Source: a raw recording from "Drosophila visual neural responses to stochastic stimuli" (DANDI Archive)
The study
The authors alter ion channel expression in single cell types of the fly motion-detection circuit and ask how the timing of excitatory and inhibitory inputs sets its speed tuning. T4 (light edges) and T5 (dark edges) are direction-selective; Tm3 is an excitatory input to T4.

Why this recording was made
It is one of many, across flies of different genotypes, and was not chosen for what it shows. This living female Drosophila carries RNAi against the potassium channel slowpoke in Tm3. The optic lobe is imaged by two-photon microscopy (930 nm), with GCaMP6f in T4 and T5 (brighter when calcium rises). Left: fluorescence. Right: dF/F against each pixel's 25th percentile in the clip, -64.6% (black) to +474.4% (white), dim pixels damped. 195 frames, each averaging 4 raw frames, cover 0 to 59.69 s at the stated 13 Hz (the series header says 3 Hz, taken as an error); this is raw frames 1-780 of 12762. 1 px smoothing, fixed contrast. Frames appear already motion-corrected, so black margins and jumps may occur; horizontal stripes or uniform flicker are probably stray stimulus light. Visual stimuli were used in the session, but what was shown in this clip is not stored. Scale not recorded; the picture may be rotated or mirrored.

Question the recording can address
Does calcium signal in T4 and T5 neurons change during this minute, and if so where and when?

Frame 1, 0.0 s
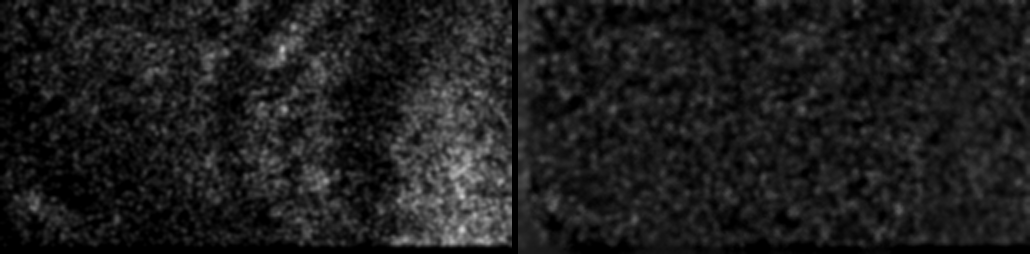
T4 and T5 neurons at the start of this minute appear to be resting near their calcium baseline. T4 dendrites lie in medulla layer 10 and T5 dendrites in the first lobula layer; both send axons to the four layers of the lobula plate, each layer serving one motion direction. Other work shows that each T4 dendrite compares excitatory and inhibitory inputs arriving with different delays from neighbouring points in space, so it responds best to light edges moving one way. Tm3 supplies part of that excitation. Here Tm3 carries RNAi against slowpoke, a calcium-activated potassium channel that helps repolarise neurons, so its signals to T4 may be altered in time course or strength. T5, which receives its main excitation from other Tm cells, should be less directly affected.

GCaMP6f fluorescence outlines a broad, brighter patch on one side, separated by a dark gap from fainter, patchy bands that are probably T4/T5 neurites. Basal brightness also reflects expression and process density, so the bright patch need not be more active, and its neuropil cannot be assigned from this frame. The dF/F map stays close to zero throughout, with only fine speckle typical of photon noise and no coherent group of active processes.

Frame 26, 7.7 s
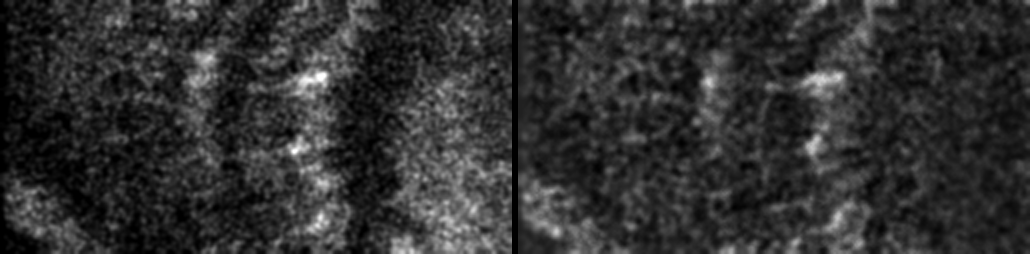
A subset of T4/T5 processes has now raised its calcium sharply, after more than six seconds in which dF/F showed only weak, short-lived patches. The rise begins at 7.4 s and is strong by 7.7 s. Four roughly parallel bands can be made out, and the signal fills segments of two: the second, counting from the outermost, and the fourth, beside the dark gap, which is strongest at a few compact spots. The third band, between them, stays near baseline. The neuropil at the opposite lower corner also rises.

The bands are probably the four lobula plate layers, where T4/T5 axon terminals are sorted by preferred direction. Activity in alternate bands would fit motion driving some direction subtypes and sparing others, with hot spots marking columns that see the effective edge.

From 7.4 s every region, even the dark gap, also gains the same small offset, probably stray light from a brightening display. It is far weaker than the hot spots and cannot explain them, but it hints that light edges are moving, which would favour T4. T5 terminals share these layers, so the signal cannot be assigned to the Tm3-T4 pathway.

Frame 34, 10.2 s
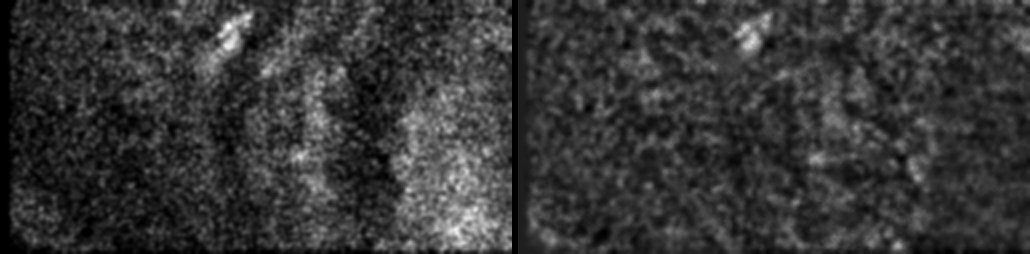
The T4/T5 response breaks up layer by layer and is largely over by 9.8 s. The second band's segment and the lower-corner neuropil fade first, the segment within about a second. The fourth band, beside the gap, stays raised until about 9.5 s, but its active sites change: the upper hot spot weakens by 8.6 s as others flare farther down the same band, and one lower spot outlasts its neighbours.

GCaMP6f usually decays within several hundred milliseconds, so this persistence suggests continued or repeated input. The reshuffled spots suggest that different columns were recruited in turn, as a moving or flickering pattern could do.

A separate focus appears at the top edge from 8.6 s, in line with the second band, just as that band's lower segment fades, so activity has probably moved up this layer. By 10.2 s a compact, elongated active patch lies slightly deeper, probably neighbouring terminals. Small tissue shifts contribute but do not explain it, because the persistent spot moved much less. Stray light keeps rising everywhere, yet the bright patch beyond the gap gains about a third over and above it, so T4/T5 processes there may be weakly active; movement could contribute.

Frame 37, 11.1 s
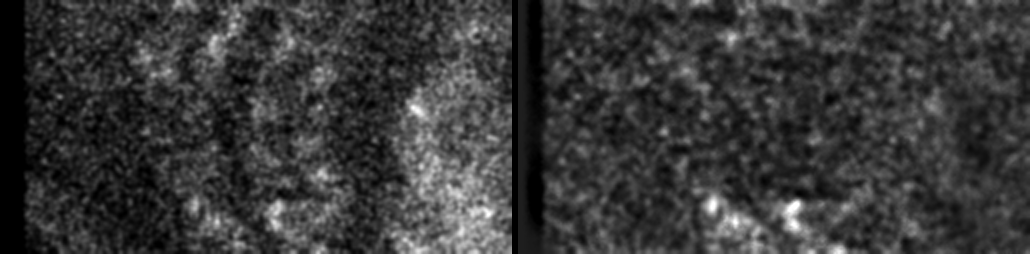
Calcium falls in the upper group of T4/T5 processes while new hot spots appear at the opposite end of the bands. The upper focus shrinks from 10.5 s and is only a weak spot in dF/F by 11.1 s, and the persistent spot beside the dark gap also fades. Fading over about a second fits calcium clearance and GCaMP6f decay once input weakens. At the lower edge, small foci at 10.8 s become two bright clusters by 11.1 s. One lies where the two outer bands converge and the other at the foot of the third band, so they are probably not in the fourth band that was active before, while most tissue between the two ends stays near baseline.

One explanation is that different columns and layers are now being driven, since lobula plate terminals are arranged retinotopically. However, the tissue is shifting, and the new clusters end at an abrupt border, so brighter neuropil may have moved into view at the lower edge. Their persistence in place would favour activity. The diffuse stray-light rise continues, but it is even across the field and far smaller than the clusters.

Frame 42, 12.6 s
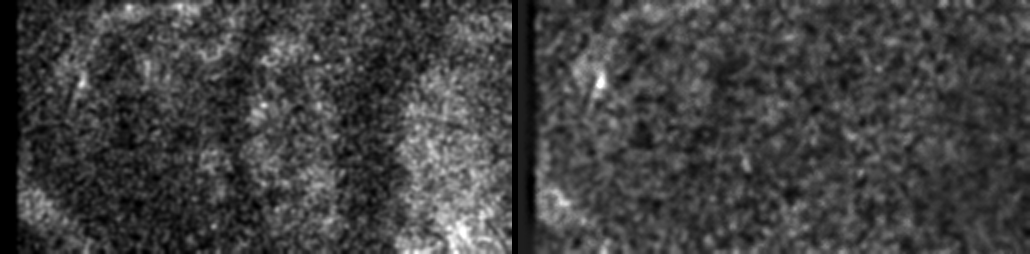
A wave of calcium has passed along T4/T5 terminals, moving column by column from the lower edge toward the top in about 1.2 s, and it uses different layers from the response at 7.7 s. It runs in the first, outermost band and in the third band, whereas the second and fourth, active before, now add little. The two clusters at the lower edge stay strong at 11.4 s. In the outermost band the active focus then appears progressively higher through 12.3 s, covering more than half of the imaged length, while the territory behind it returns to baseline. The third band follows, with its strongest site about halfway up at 11.7 to 12.0 s and fading by 12.3 s.

Because the bands and the border of the bright patch barely move, the earlier idea that brighter neuropil had shifted into view now looks unlikely. Since terminals are retinotopic, a moving edge is a probable cause. Stray light has been rising since 7.4 s, so light edges, and therefore T4, are the likelier source. The switch from one alternate pair of layers to the other suggests that the local motion direction changed within this brightening.

By 12.6 s both bands are quiet, but a compact focus lights up in an outer arc, and the lower corner has been raised since 12.3 s. These may belong to another layer or different neuropil, so their drive is uncertain.

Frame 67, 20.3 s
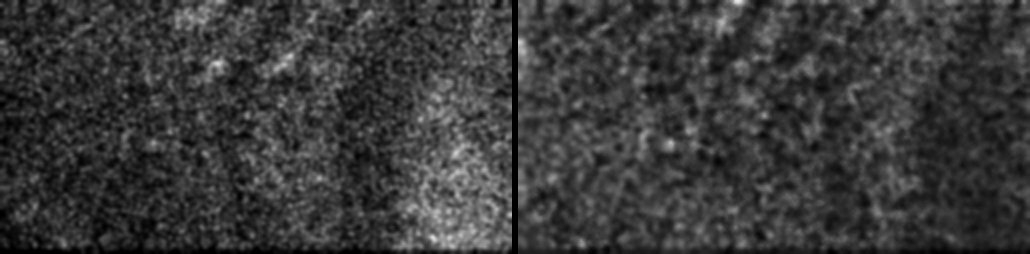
T4 and T5 neurons return to rest and stay there for most of these seven to eight seconds. The outer-arc focus and the raised lower corner have both lost their signal by 13.8 s, so those responses were brief, and no further wave runs along the bands. Stray light stopped rising at about 13.5 s and then held a high plateau until about 20.5 s, so the display was probably bright but unchanging. T4 and T5 are known to signal moving edges rather than steady light, and calcium is pumped out as GCaMP6f returns to baseline. The dF/F map looks greyish only because this stray light lifts every dim region. The quiet state also gives no sign that slowpoke knockdown in Tm3 causes lasting T4 excitation.

Processes at the upper edge are brighter from about 15 to 19 s, intermittently. They may be weakly active, or bright neurites may be drifting into view. By 20.3 s the tissue has shifted, and the scattered upper spots could be partly due to that. The patch beyond the gap is dimmer, either from tissue drift or because an earlier weak rise has faded.

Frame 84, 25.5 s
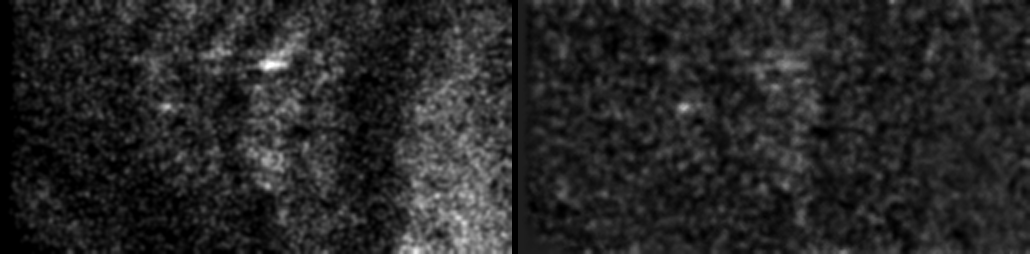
T4 and T5 neurons stay quiet until about 22.8 s, then a weaker, patchier calcium rise builds along the third band, one layer in from the dark gap. The stray light has been falling since about 20.9 s, so the display is probably darkening, and dark edges driving T5 are the likelier cause. At 23.1 to 23.7 s compact sites in the band's lower half brighten, with fainter counterparts low in the outermost band. A lower cluster remains raised at 24.6 s as sites higher up join. At 25.2 to 25.5 s an elongated process near the top is brightest, and a focus appears about halfway up the outermost band. This upward sequence fits successive columns being driven, but it is slower and less orderly than the wave at 11.4 to 12.3 s.

The falling stray light hides part of this response in dF/F. Once it is allowed for, the upper process is more than three times its resting brightness, so a true calcium rise is likely, although tissue shifts of this size can also bring a neurite into view. The bright patch shows no coherent rise.

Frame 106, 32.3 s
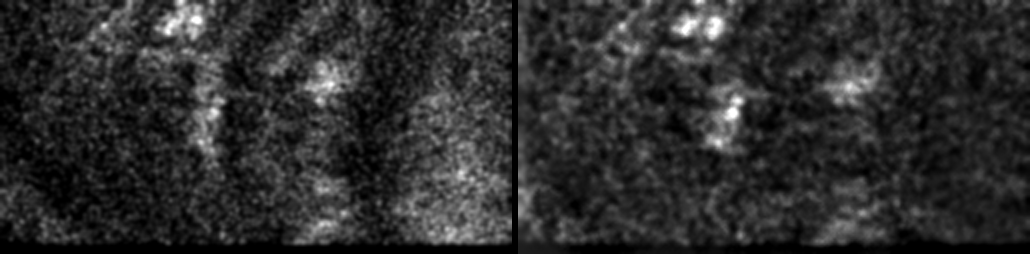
T4 and T5 neurons finish one response and by 32.3 s have started another in different layers. The weak activity at 25.5 s first strengthens: at 25.8 to 26.5 s a cluster in the third band and a compact patch halfway along the outermost band are both raised. The third band fades by 26.8 s and the outermost patch by 27.7 s, just as the stray light reaches its floor, so the dark-edge drive has probably ended. The processes then rest through 31.4 s in steady dim light.

Stray light begins to rise again at about 31.7 s, and calcium rises with it. The upper-middle segment of the second band comes first, at 31.7 s, and the fourth band, beside the gap, joins at 32.0 to 32.3 s; a bright pair at the upper edge cannot be assigned. These are the same two layers that opened the response at 7.7 s, when the light also began to rise. Light edges exciting T4 subtypes of these two layers are a probable cause. The first and third layers, used at 26 s, stay quiet, so the effective motion direction probably differs. The gap has not shifted enough to explain this switch, and the patch beyond it shows little rise.

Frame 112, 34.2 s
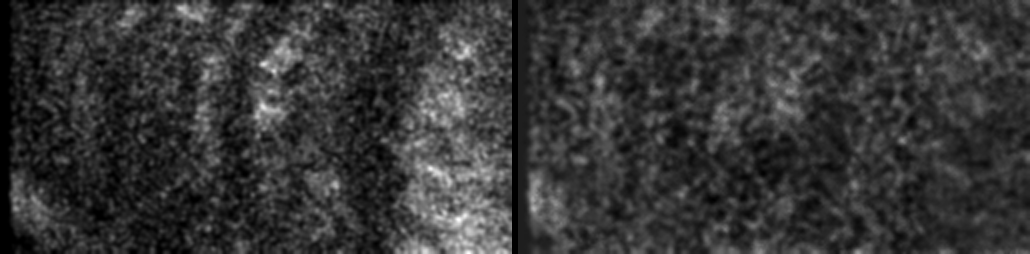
T4 and T5 neurons keep responding for about another second, then hand the activity to another layer. In the second band, the strongest activity moves from the upper part of the segment at 32.3 s to its lower end by 32.6 s and stays there through 33.2 s, while the focus beside the dark gap weakens by 33.5 s. The upper-edge cluster instead strengthens and stays at its peak until about 33.5 s, when an oblique outer process is also raised. Sites peaking at different times suggest continuing input to different columns or layers.

The second band narrows to a thin active strand at 33.5 s and is only faintly raised by 33.8 s. GCaMP6f decay after input stops fits this timing, although tissue or registration shifts may exaggerate the loss. Meanwhile the third band starts to respond at its upper end: one site reaches about two and a half times its resting brightness at 33.8 s, and a site below it about three times by 34.2 s. Their dF/F looks modest beside the earlier hot spots, but the timed, downward order suggests calcium rather than basal brightness. The raised lower corner lies at a shifting border, so its activity is uncertain.

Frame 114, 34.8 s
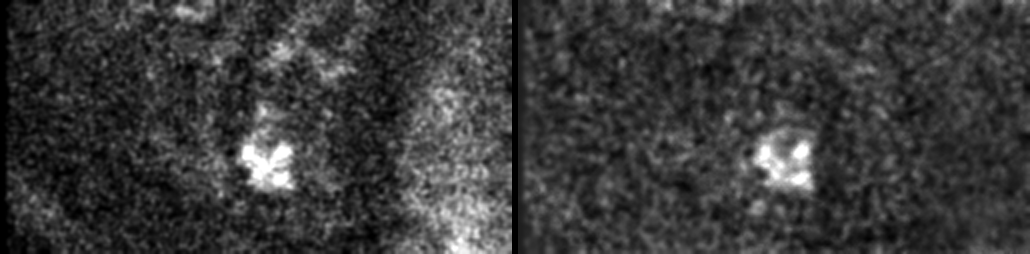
T4 and T5 neurons continue the third-band response that began at 33.8 s, and it concentrates in a small group of terminals. At 34.5 s calcium is raised in a loose patch with several hot spots in the third band, with one compact site in the second band. By 34.8 s the second-band site is back near baseline, while the third band holds an intense cluster of about four hot spots, lower than the patch of 0.3 s before. The territory above it has largely dimmed.

The upper neurites and the border of the bright patch move too little to explain this step, so neighbouring columns were probably recruited in turn. The direction is opposite to the wave at 11.4 to 12.3 s, yet the layer is one of the two used then. Terminals of one layer share a preferred direction, so the direction in which activity runs along the band need not reveal it: an edge moving obliquely could sweep the column map either way. The separate hot spots are probably axon terminals or boutons of a few neighbouring cells, with the sharp flank toward the gap perhaps marking a layer boundary.

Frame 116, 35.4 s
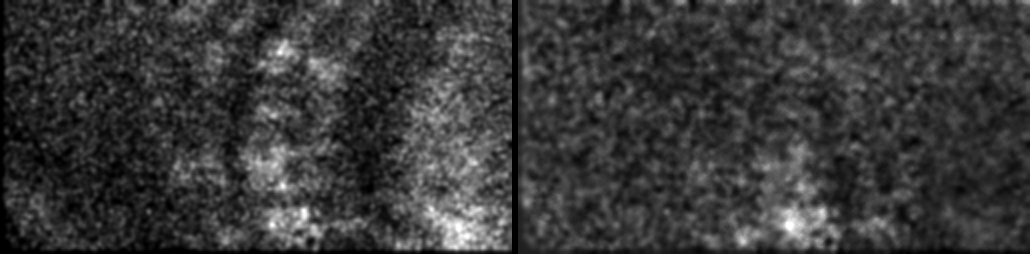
T4 and T5 neurons pass the calcium signal on to lower sites along the third band, continuing the sequence that began at 33.8 s. The intense group of terminals has lost only about a fifth of its rise by 35.1 s, while a thin active strand appears just below it. By 35.4 s the group's rise is down by more than half, and a compact cluster near the lower edge is the strongest site. The upper neurites and the fading group stay in place, so tissue shift cannot explain this step.

Successive lower positions strengthen the case for a travelling response opposite to the wave at 11.4 to 12.3 s, probably as an edge excites neighbouring columns in turn. Stray light is still rising, so a light edge and T4 terminals are the likelier source. The decline within about 0.6 s fits GCaMP6f decay after each column's input ends, with no sign of prolonged firing.

Weaker foci flank the new cluster and may belong to adjacent layers, but they lie close to a shifting border. The bright patch beyond the gap is diffusely raised by about a third after allowing for stray light, far less than the hot spots.

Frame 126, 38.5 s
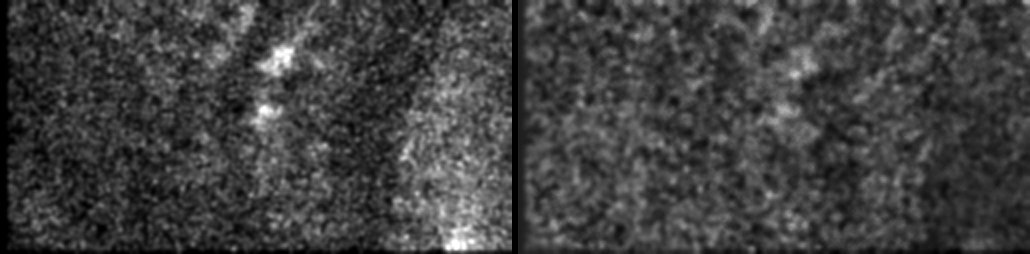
T4 and T5 neurons finish the downward-travelling response, rest, and then show one brief local rise. The cluster near the lower edge keeps only a weak dF/F spot at 36.0 s and has lost it by 36.3 s, so this last site also clears within about a second, as expected for GCaMP6f decay once its input ends. Two upper sites in the same band stay raised until about 36.6 s. The wave has probably left the imaged columns, and Tm3 slowpoke knockdown again leaves no visible lasting excitation here.

At 38.2 s the same two upper sites jump to roughly three to five times their resting brightness and are already somewhat weaker at 38.5 s; a site at the top of the second band is also raised. They were active in the wave of 33.8 to 34.5 s. Their dF/F looks modest against the high stray light, which has just reached its plateau. The neighbouring bands change little, so a brief calcium response, perhaps to the last of the light edges, is more likely than labelled neurites drifting into focus. A small lasting change of tissue position begins at about the same time, so some contribution from focus cannot be excluded.

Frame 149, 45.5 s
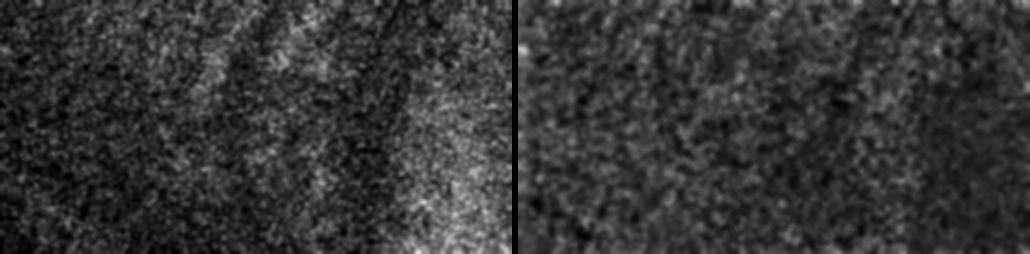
T4 and T5 neurons stay near their calcium baseline for most of these seven seconds, with no new wave. The two upper sites that brightened at 38.2 to 38.5 s have lost most of their signal by 39.1 s without recruiting neighbours. A decay over several hundred milliseconds is what GCaMP6f would show after a brief local calcium rise.

At 40.9 s several upper neurites brighten, but dF/F rises only weakly, in a patch of the band beside the dark gap that is gone by 41.8 s. A small focus at 44.3 s lies on the edge of the bright patch, where slight tissue movement can mimic activity. By 45.5 s the bands are still faintly visible from basal GCaMP6f, without coherent dF/F.

The likely reason is a pause in effective visual drive, as after 13.8 s: stray light again holds a high plateau until about 44.6 s, so the display was probably bright but unchanging. It has started to fall by 45.5 s. This second long rest again gives no sign of sustained T4 excitation from Tm3 slowpoke knockdown.

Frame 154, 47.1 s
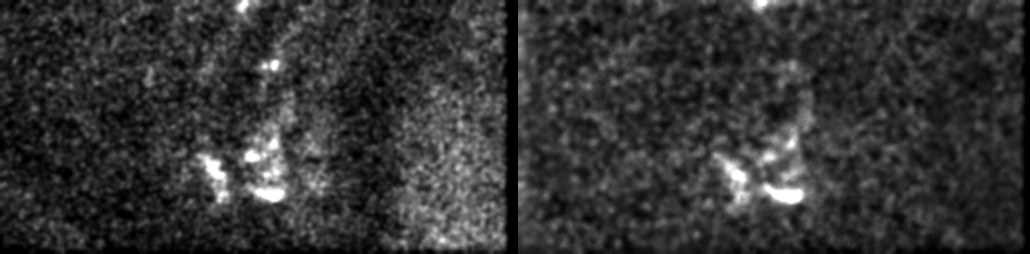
T4 and T5 neurons leave their rest and respond strongly again, with calcium passing down the third band, one layer in from the dark gap. The processes are still quiet at 45.8 s. A pair of upper sites rises at 46.2 s, an intense spot joins just below by 46.5 s, and activity spreads to lower sites at 46.8 s. By 47.1 s the strongest terminals form a crescent lower still, while the 46.5 s hot spot is only a faint residue. The tissue shifts too little to explain this stepwise spread, so an edge probably excites neighbouring columns in turn, in the same direction and layer as at 33.8 to 35.4 s. This time the stray light is falling, so a dark edge and T5 terminals are the likelier source.

The second band, the next layer outward, joins at 46.8 s and strengthens in place by 47.1 s, while the outermost band stays quiet. A second direction subtype is therefore also driven. A focus at the upper edge, in line with this second band, brightens too, which a single downward wave does not explain. The bright patch stays near baseline, arguing against stray light as the cause of the hot spots.

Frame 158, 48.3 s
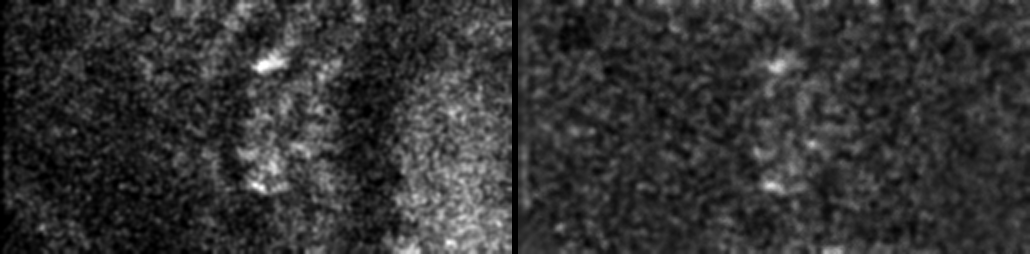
T4 and T5 neurons end this response in one layer but keep responding in the other. The second band loses about half its rise between 47.1 and 47.4 s and most of the rest by 47.7 s. In the third band the crescent stays strong at 47.4 s and then fades to well under half of its peak, but the band as a whole does not return to rest: averaged along its length, it is still almost three times its resting brightness at 48.3 s. Input has probably stopped in the second layer and continues in the third, since GCaMP6f decay alone would have cleared the signal. The registration margin jumps at 47.4 s, so some out-of-plane movement may exaggerate the second band's drop.

No strong sites appear below the crescent, although that territory is still in view. The downward wave therefore stops short of the lower edge, unlike at 35.4 s. The upper sites in the same band rise again from 47.4 to 48.3 s, so several columns are now active together. The falling stray light masks much of this in dF/F. Continued darkening, and hence dark-edge drive of T5, would fit; a slow focal shift may add to it.

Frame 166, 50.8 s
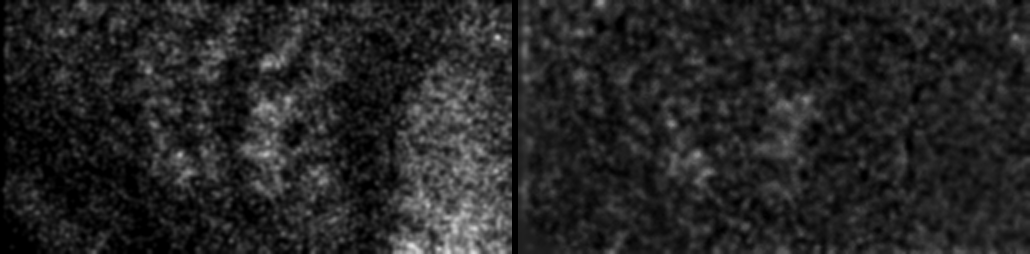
T4 and T5 neurons sustain their response in the third band until about 50.5 s, without a new ordered wave. The band carries signal along much of its length, averaging about three times its resting brightness from 48.6 to 50.5 s and about twice by 50.8 s. The upper neurite stays bright through 50.2 s and has faded by 50.5 s, while sites just below it strengthen. The stray light falls throughout and is almost at its floor by 50.8 s. That is why the dF/F looks modest, and it suggests that dark edges kept driving T5 until the darkening ended. The signal has now lasted more than four seconds in this layer, too long for GCaMP6f decay, although a focal shift could add to it.

A thin process bridges the first, outermost band and this one at 49.8 and 50.5 s, then is lost. It is probably a T4/T5 fibre crossing the layers, as these neurites are known to do in the lobula plate, either active or drifting into focus. A weak signal in the outermost band lies in its upper part at 49.5 to 49.8 s and in a small patch low down by 50.8 s, so its columns may have been driven in turn.

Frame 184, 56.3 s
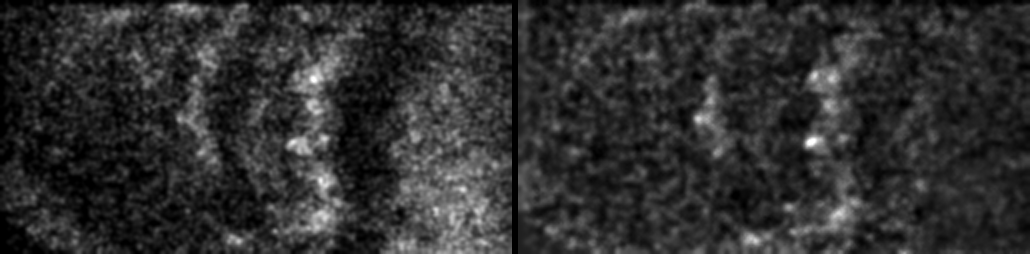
T4 and T5 neurons rest for about four seconds and then respond again, in alternate layers. The signals at 50.8 s are gone by about 52 s. A bright spot low in the band beside the dark gap shows only slight dF/F at 53.5 s, so it is probably mostly basal fluorescence.

The second band rises first, from 55.4 to 55.7 s, in an upper-middle segment, and the fourth band, beside the gap, follows from 56.0 s. By 56.3 s calcium is raised at several compact sites, probably terminals, along most of the fourth band. The third band, which carried the 46 to 50 s response, stays near baseline. This is the pair of layers that opened the responses at 7.7 and 31.7 s, and each time the onset coincides with stray light starting to rise. A light edge exciting T4 subtypes of these layers is the probable cause.

Activity spans separated sites at once, so several columns may be driven together, although a fast sweep is possible. The bright patch brightens only slightly, so the hot spots are not stray light. Some focal shift is likely, but it would not easily favour two bands over the one between.

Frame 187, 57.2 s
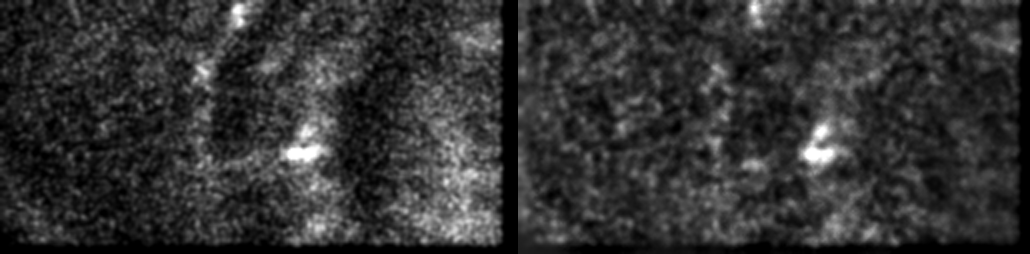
T4 and T5 neurons keep responding in the same two bands, but the two layers now behave differently. In the fourth band, beside the dark gap, calcium rises further at several sites at 56.6 s. Activity then narrows to one intense group of terminals about halfway along, while sites above and below fade. This group is raised throughout these 0.9 s and grows, so its columns probably receive continued or repeated input while their neighbours' GCaMP6f signal decays.

In the second band, the strongest sites lie midway and in its upper part at 56.6 s and near the upper end at 56.9 s. By 57.2 s a bright focus appears at the upper edge, in line with the band, with only weak spots behind it. This fits columns recruited in turn, and it repeats what this same band did at 7.7 to 9.5 s, when its upper segment was followed by a focus at the top edge. A light edge moving as it did then is therefore plausible, though the stimulus is not recorded. The tissue shifts slightly, but the persistent group drifts the opposite way, so movement cannot explain this advance.

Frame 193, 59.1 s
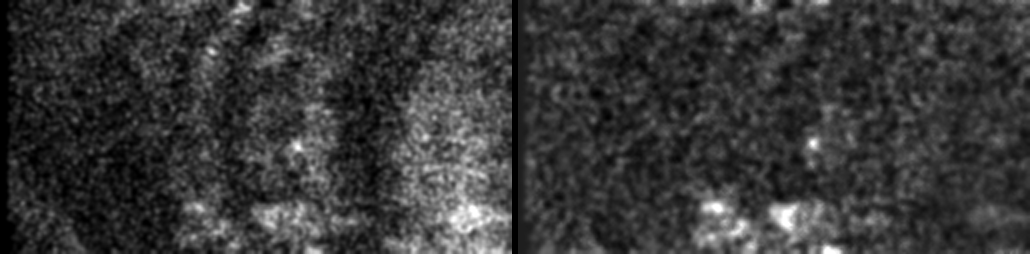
T4 and T5 neurons sustain the focal response beside the dark gap until about 58.5 s, then let it fade as activity appears at the lower end of the other two layers. The group of terminals halfway along the fourth band has now been raised for more than two seconds. GCaMP6f decay alone would not explain this, so its input probably continued or repeated. It dims by 58.8 s and shrinks to one spot by 59.1 s. A thin process joins it to the second band, with a small active swelling at 57.5 and 58.5 s. This is probably a fibre crossing the layers, partly moving in and out of focus.

Small foci at the lower edge at 58.8 s become two strong clusters by 59.1 s, one at the foot of the outer bands and one at the foot of the third. The order resembles 7.7 to 11.1 s, when the second and fourth bands led and similar clusters preceded the upward wave, so a similar stimulus may be recurring. However, the clusters begin at an abrupt border that continues faintly into the bright patch, so movement or stray light may contribute, and no wave is yet visible.

